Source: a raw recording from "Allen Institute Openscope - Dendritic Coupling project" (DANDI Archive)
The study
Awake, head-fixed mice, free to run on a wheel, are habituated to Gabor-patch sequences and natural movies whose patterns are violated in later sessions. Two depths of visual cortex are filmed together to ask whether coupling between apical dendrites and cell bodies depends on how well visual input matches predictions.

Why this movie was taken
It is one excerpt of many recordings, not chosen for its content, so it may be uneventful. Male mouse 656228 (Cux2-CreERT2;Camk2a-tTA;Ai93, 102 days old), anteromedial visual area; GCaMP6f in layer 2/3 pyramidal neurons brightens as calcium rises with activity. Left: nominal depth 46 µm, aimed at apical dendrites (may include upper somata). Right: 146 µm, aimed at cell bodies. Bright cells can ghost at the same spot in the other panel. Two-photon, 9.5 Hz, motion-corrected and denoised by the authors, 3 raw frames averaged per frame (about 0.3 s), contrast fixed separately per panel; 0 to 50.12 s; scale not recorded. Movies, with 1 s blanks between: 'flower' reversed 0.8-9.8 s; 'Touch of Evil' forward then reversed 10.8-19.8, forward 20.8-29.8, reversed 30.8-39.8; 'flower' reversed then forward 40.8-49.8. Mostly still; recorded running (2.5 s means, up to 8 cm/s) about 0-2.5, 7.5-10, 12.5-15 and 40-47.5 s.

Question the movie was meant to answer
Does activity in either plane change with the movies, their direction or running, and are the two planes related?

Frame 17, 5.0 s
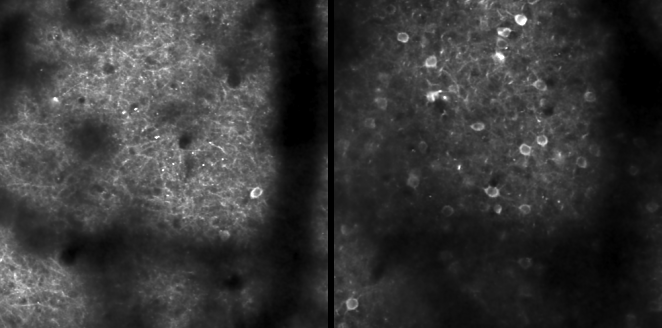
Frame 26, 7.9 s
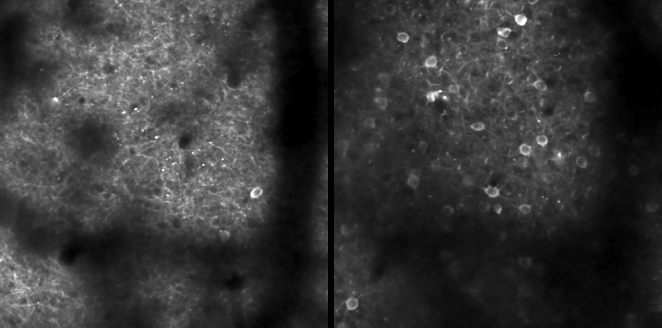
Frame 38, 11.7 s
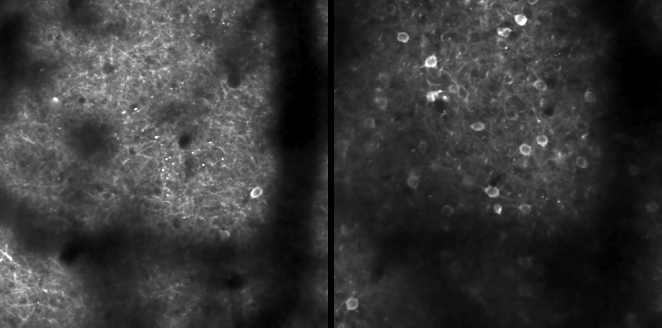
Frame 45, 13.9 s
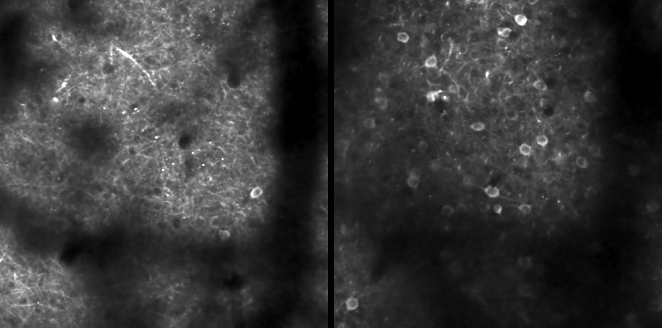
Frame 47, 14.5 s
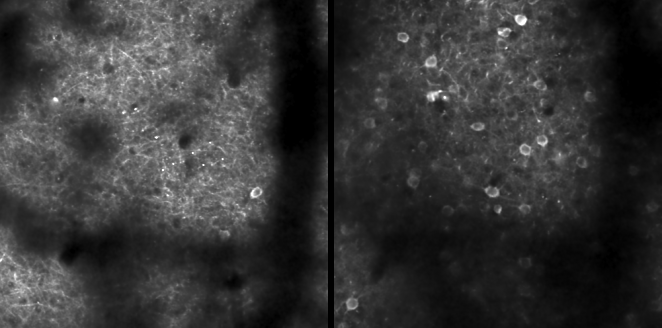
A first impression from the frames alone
A small deep site lights at the same moment of two presentations of reversed 'flower', 40 s apart. Seen: the spot is bright at 5.0 s and at 45.1 s, and not bright in the other contact-sheet frames. Both are 4.2-4.3 s into a clip that begins with reversed 'flower' (starts 0.8 and 40.8 s), so if the clips begin on the same frame the mouse saw nearly the same image. The mouse ran only at the second, so running is not required. The notes do not follow this site individually. Inference: a candidate stimulus-locked dendritic or axonal event. At 32.8 s the dim soma's neurite appears to run toward this spot, yet that soma is not bright at 5.0 or 45.1 s, so it could be a local dendritic event that spares the soma, or an unrelated process crossing there. Caution: only two events, and the sheets sample about a third of the frames.

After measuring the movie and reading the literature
A tiny dendrite-like spot fires on movie cue
In mouse visual cortex, a spot of about 2 by 4 pixels, possibly a dendrite in cross-section, lit up only twice in 50 seconds, both times 4.2-4.3 s into a clip beginning with the same reversed movie; what looks like the same spot had kept time with another movie a week earlier but did not repeat the 4.2 s response three days later.

First, what went against the claim. The 4.2 s response failed in 0 of 1 further test: three days later the same place is silent at that time of a reversed 'flower' clip and fires at 7.11 s instead. The switch time is not recorded, so a changed stimulus is possible. Also the site was picked for its coincidence; about 29% of such movies would give at least one site at the film lag by the neighbouring-lag rate. A z-stack and the other repeats in the session could not be examined.

The observation itself is right. A spot of about 2x4 px brightens in 2 of 2 clips that begin with reversed 'flower', at 4.24 and 4.28 s (dF/F 1.38 and 1.18), and in 0 of 3 other clips. Panel shift is at most 0.05 px, no frames repeat and the other panel is silent at that xy. Three-frame averaging limits timing to about 0.3 s and can blur, but cannot create, a matched pair 40 s apart; denoising can smear neighbouring frames only (established knowledge, not tested on raw data). Contrast clipping touches one frame. The 50 s excerpt is the main limit: it holds just two reversed-'flower' starts.

A session seven days earlier was not used to choose the site. The spot is re-found there (r 0.60, control maximum 0.32) and fires in 2 of 2 'worms' at 8.34 and 8.29 s, 0 of 2 'Touch of Evil', and in 'flower' at 8.06 s. Chance of any same-film match is 0.04, and two of those events lie in population bursts. Same-film lags are over-represented among deep sites in 3 of 3 movies that repeat a film, including one other mouse, so film-driven activity is common in these recordings.

The dendritic part is inference. The dim soma does not fire at either main-movie event and its neurite fades before the spot, though it rises at 2 of 6 events across movies. Shallow spots accompany the site: one exceeds the shifted null (0.90 against 0.84), two do not; 3 of 20 event-1 sites return at event 2 (p=0.017) but 0 of 20 in reverse. A dendrite of an out-of-plane cell with tuft above is favoured over a bouton or the soma beside it, but not shown.

Nearest opened paper is PMC8397750, which describes sparse, temporally precise movie episodes with gain drift in mouse V1. Trunk-tuft coupling is known for layer 5 (PMC6974354) and traversing dendrites for the sister dataset (PMC10192216). What remains new is one more example, in AM. No paper on this dataset was found.

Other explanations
(1) Local event in a neurite of the dim soma (436,165), soma spared. FOR: its neurite brightens up to x=454 at frame 103, pointing at the spot. AGAINST: signal falls from 0.13 at x=452 to 0.03 at x=458, the spot is z 1.7 when the soma fires, soma z is 0.1 and -0.1 at the two events, r=0.02. But the dim soma does rise at 2 of 6 events over three movies (z 10.8 in rec_15985006, about 3 at rec_15984934 frame 125), both with widespread activity. About 0.1. (2) Process of the soma at (468,181), beside the spot: z 1.8 and 2.6 in the main movie, 1.5, then 1.1, 4.2, 0.2 elsewhere, dF/F mostly 0.04-0.07, like blur. Not excluded, about 0.15. (3) Axon bouton: about 0.15; cannot be separated from a dendrite at this size. (4) Coincidence, or arousal/running burst: the second event follows running; the first is in a quiet field. About 0.2. (5) Clip-time locking, not image locking: the site fires at 8.1-8.3 s of both 'worms' and 'flower' in rec_15984934, but of 0 of 2 'Touch of Evil' clips there; about 0.1. (6) Motion, splice, crosstalk or processing artefact in the main movie: below 0.03. (1)-(3) are sources and (4)-(6) causes, so the probabilities do not sum to one.

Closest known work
Nearest: PMC8397750 (Xia et al. 2021, opened). Same: mouse L2/3 two-photon cells respond to repeated movies sparsely, in temporally precise episodes whose gain changes over weeks, which would fit the missing response 3 days later. Differs: V1, GCaMP6s, many repeats, not reversed film. Left as new: only an example in AM, in a dendrite- or axon-sized spot. PMC6974354 (Francioni et al. 2019, opened): trunk and tuft calcium events mostly global, branch-specific ones under 3%; layer 5 V1, gratings and darkness. PMC10192216 (Gillon et al. 2023, opened): says dendritic ROIs likely include dendrites vertically traversing the planes. PMC10860604 (opened): dendrites and somata under pattern violation, Gabors and visual flow. PMC6879601 (opened): L2/3 dendrite ablation in V1, background only. PMC10619982 not opened, abstract opening only: movie-selective responses in many mouse areas.

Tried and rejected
Whole-plane correlation at the film lag: lag 127 not special (rank 11 first half, 16 second half, counted from 0), so any locking is carried by few sites. Shallow sites in the main movie: 3 of 44 neighbouring lags are as high as 127; not used. First dim-soma ROI (435,175) was misplaced and replaced. rec_15985006 frame 153 as a cross-plane match: rejected as non-specific. Mirror-image account (4.2 s reversed = about 4.8 s forward if reversal spans the clip): no forward event there in rec_15984934 (max -0.06 at 3.6-4.9 s). Cross-validation trained on event 2: 0 of 20. Cannot be run here: z-stack, further 'flower' repeats, film frames and switch times.

